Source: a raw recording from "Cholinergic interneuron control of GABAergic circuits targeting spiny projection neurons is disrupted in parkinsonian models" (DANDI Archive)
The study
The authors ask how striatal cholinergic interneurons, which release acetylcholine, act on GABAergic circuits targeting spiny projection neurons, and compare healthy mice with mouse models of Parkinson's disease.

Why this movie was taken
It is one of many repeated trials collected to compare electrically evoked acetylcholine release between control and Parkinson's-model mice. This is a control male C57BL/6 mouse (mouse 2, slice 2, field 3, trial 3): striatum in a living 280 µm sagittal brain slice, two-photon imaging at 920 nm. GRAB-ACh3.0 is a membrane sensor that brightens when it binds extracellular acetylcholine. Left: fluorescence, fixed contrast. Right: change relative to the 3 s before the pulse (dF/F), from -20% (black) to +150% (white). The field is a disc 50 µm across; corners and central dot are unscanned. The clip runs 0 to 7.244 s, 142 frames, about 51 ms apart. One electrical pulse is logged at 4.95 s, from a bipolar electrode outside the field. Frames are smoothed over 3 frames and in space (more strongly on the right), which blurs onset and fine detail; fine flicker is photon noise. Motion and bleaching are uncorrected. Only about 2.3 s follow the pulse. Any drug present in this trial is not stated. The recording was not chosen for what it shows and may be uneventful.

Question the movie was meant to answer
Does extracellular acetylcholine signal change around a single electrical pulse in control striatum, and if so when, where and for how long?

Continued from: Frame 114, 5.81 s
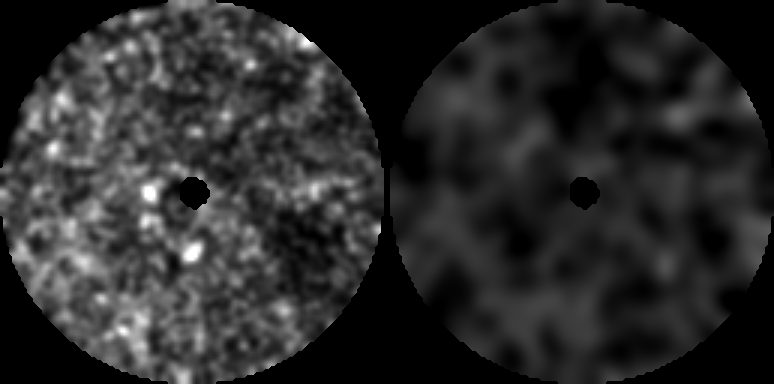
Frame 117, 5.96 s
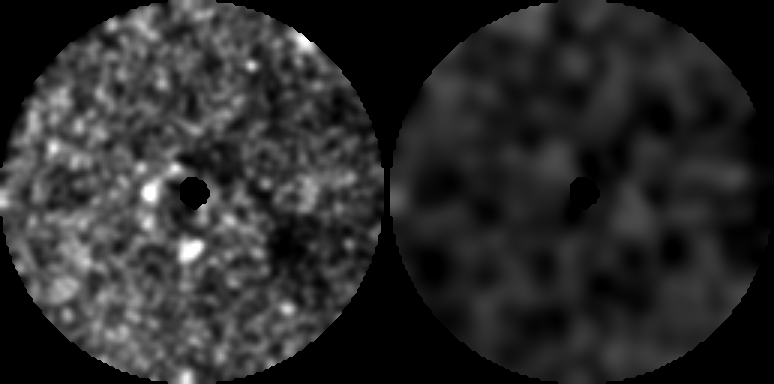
The striatal neuropil remains near its pre-pulse level about 1 s after the shock, with no late, field-wide GRAB-ACh3.0 rise or fall beyond 2%. By now even this slow sensor has released nearly all the acetylcholine from the evoked pulse, so the flat signal fits a single brief release followed by clearance by acetylcholinesterase.

Local fluctuations still lack the signature of release. The compact spot in the neuropil on the far side of the sensor-poor patch from 5.81 s is weaker at 5.86 s and gone by 5.91 s, faster than bound sensor should dim. A patch between the centre and the sensor-poor region strengthens from 5.91 to 5.96 s, and a short streak reaches toward the nearby edge. Spontaneous release from a cholinergic axon is conceivable, but both are at flicker level and last little longer than the smoothing. Dips beside the centre change position over the same frames, which favours photon noise over a pause in tonic acetylcholine release.

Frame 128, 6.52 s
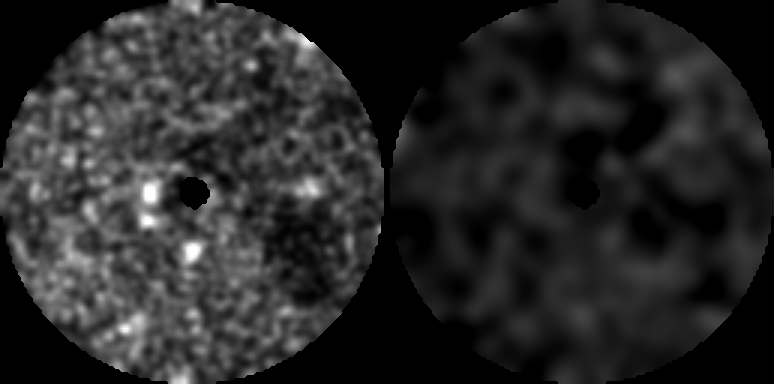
The striatal neuropil stays near its pre-pulse level through 6.52 s, almost 1.6 s after the shock. The field-averaged GRAB-ACh3.0 signal only sags slowly, to 2 to 3% below baseline, continuing the gentle decline seen before the pulse, so bleaching explains it better than a fall in tonic acetylcholine. If cholinergic interneurons paused and then resumed firing together, the rebound might raise acetylcholine broadly, but none is visible.

The strongest local candidate is a patch at the field edge beyond the sensor-poor region. It appears by 6.06 s, is brighter and nearer the edge at 6.17 s, and has mostly faded by 6.27 s. Spontaneous release from a nearby varicosity is conceivable, but its shift toward the edge, where photons are few, makes noise likelier. The patch between the centre and the sensor-poor region is gone by 6.06 s, which removes that candidate.

Dips beside the centre at 6.42 and 6.52 s change shape and lie where fluorescence is weak, so they are poor evidence for falling tonic acetylcholine. The sensor-poor patch remains in place, consistent with a soma or fibre bundle.

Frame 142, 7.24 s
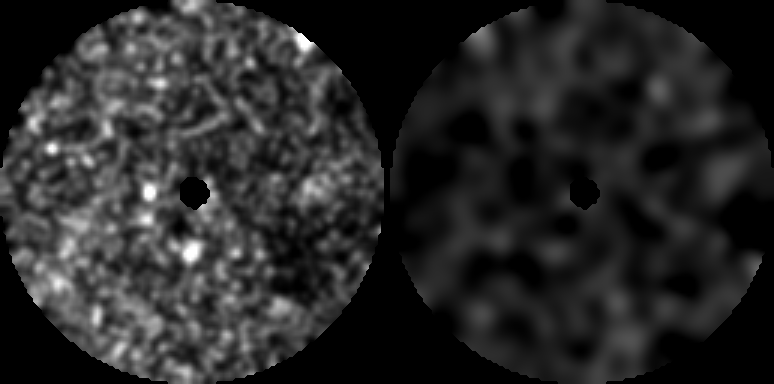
The striatal neuropil ends the recording at its drifting pre-pulse level, about 2.3 s after the shock. The field-averaged GRAB-ACh3.0 signal is 1 to 4% below baseline, in line with the slow decline that preceded the pulse, with no sign of sustained or rebound acetylcholine release.

The edge zone beyond the sensor-poor patch is raised again from about 6.78 to 7.04 s, by up to 15% over the rest of the field. That outlasts the smoothing, so local spontaneous release is not excluded. Still, its outline and peak shift without a clean decay, and the excursion is only about twice the zone's usual flicker.

Fine strands at 7.24 s resemble axons or dendrites, but they appear abruptly across the field, where the final frame has fewer neighbours to average, so they are probably noise.

Overall, this trial supports one brief evoked acetylcholine rise, about 19% at its peak near 5.04 s and over by about 5.6 s. It is smaller than the 45 to 56% reached in two fields of another slice from this mouse. Fewer recruited axons, electrode distance, a less responsive sensor or an unstated drug could each explain that, and this trial cannot choose among them.

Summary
Striatal cholinergic interneurons spread acetylcholine through dense, overlapping axons. Acetylcholinesterase destroys it quickly, while GRAB-ACh3.0 on nearby membranes reports it more slowly. Before the pulse the neuropil shows no coordinated release. The field-averaged sensor signal sags from about 8% above baseline to near zero over the first 1.2 s, as it also does in other slices of this study, so bleaching is the likeliest cause; tonic release may continue but would be hidden in the baseline. Local patches and streaks mostly vanish or move within 50 to 150 ms and are probably photon noise.

Around the logged 4.95 s pulse, the neuropil responds clearly. The field average jumps to 7% at 4.93 s and 17% at 4.98 s, peaks near 19% at 5.04 s, halves in about 0.2 s, is still 7% at 5.29 s, and is back within noise by about 5.5 to 5.65 s. A synchronous discharge of cholinergic axons followed by enzymatic clearance fits this course. From then to 7.24 s the neuropil shows no prolonged release, shared undershoot or rebound, only a slow decline that continues the pre-pulse trend. A dim, probably sensor-poor patch and several bright spots persist in place, so the tissue moved very little.

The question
Yes, extracellular acetylcholine signal changes. It rises with the pulse, reaches about 19% within 0.1 s, and lasts roughly 0.6 s. The peak is about 20 times the fluctuation of the field average before the pulse. Smoothing over three frames, and a scan that probably spans the pulse, explain why the rise seems to begin at 4.93 s, so onset is known only to within about a frame. The rise covers most of the field but is uneven: strongest, at 50 to 70%, in neuropil on the side away from the sensor-poor patch, and absent from a patch roughly 10 µm wide around the bright spots. Single release sites cannot be resolved. The decay is ordinary for this preparation, since other control slices halve in 0.15 to 0.3 s. The peak is smaller than the 45 to 56% seen in two fields of another slice from this mouse, for reasons this trial does not show. That the signal is acetylcholine rests on the sensor's selectivity; no blocker was tested here.

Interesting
1. The evoked rise is patchy in a repeatable way within the trial: zones that rise most at 4.98 to 5.14 s are still the highest at 5.29 to 5.45 s (pattern correlation about 0.5, against none with pre-pulse frames), and the pattern is gone by 6.2 s. Uneven varicosity density, axon recruitment or sensor level could cause this. I am fairly confident the pattern is partly real, not of its cause. Repeated trials in this field, and saturating the sensor with acetylcholine, would separate release from sensor differences.

2. A dim patch about 10 µm across persists from start to finish beside the neuropil. It could be a spiny projection neuron soma or a fibre bundle, where release and sensor binding would differ from neuropil. I am confident it is structural, not of its identity. A cell fill, structural dye or z-stack would test this.

3. The neuropil shows no broad dip after the pulse, although in other work cholinergic interneurons pause for about 0.6 s after a single evoked spike (PMC12187130). Perhaps few paused, tonic acetylcholine adds little sensor signal here, or the evoked tail covers the dip. A shared fall of more than about 3% should have shown. Blocking muscarinic binding with scopolamine would reveal the tonic component, and interneuron recordings during imaging would show whether they pause.

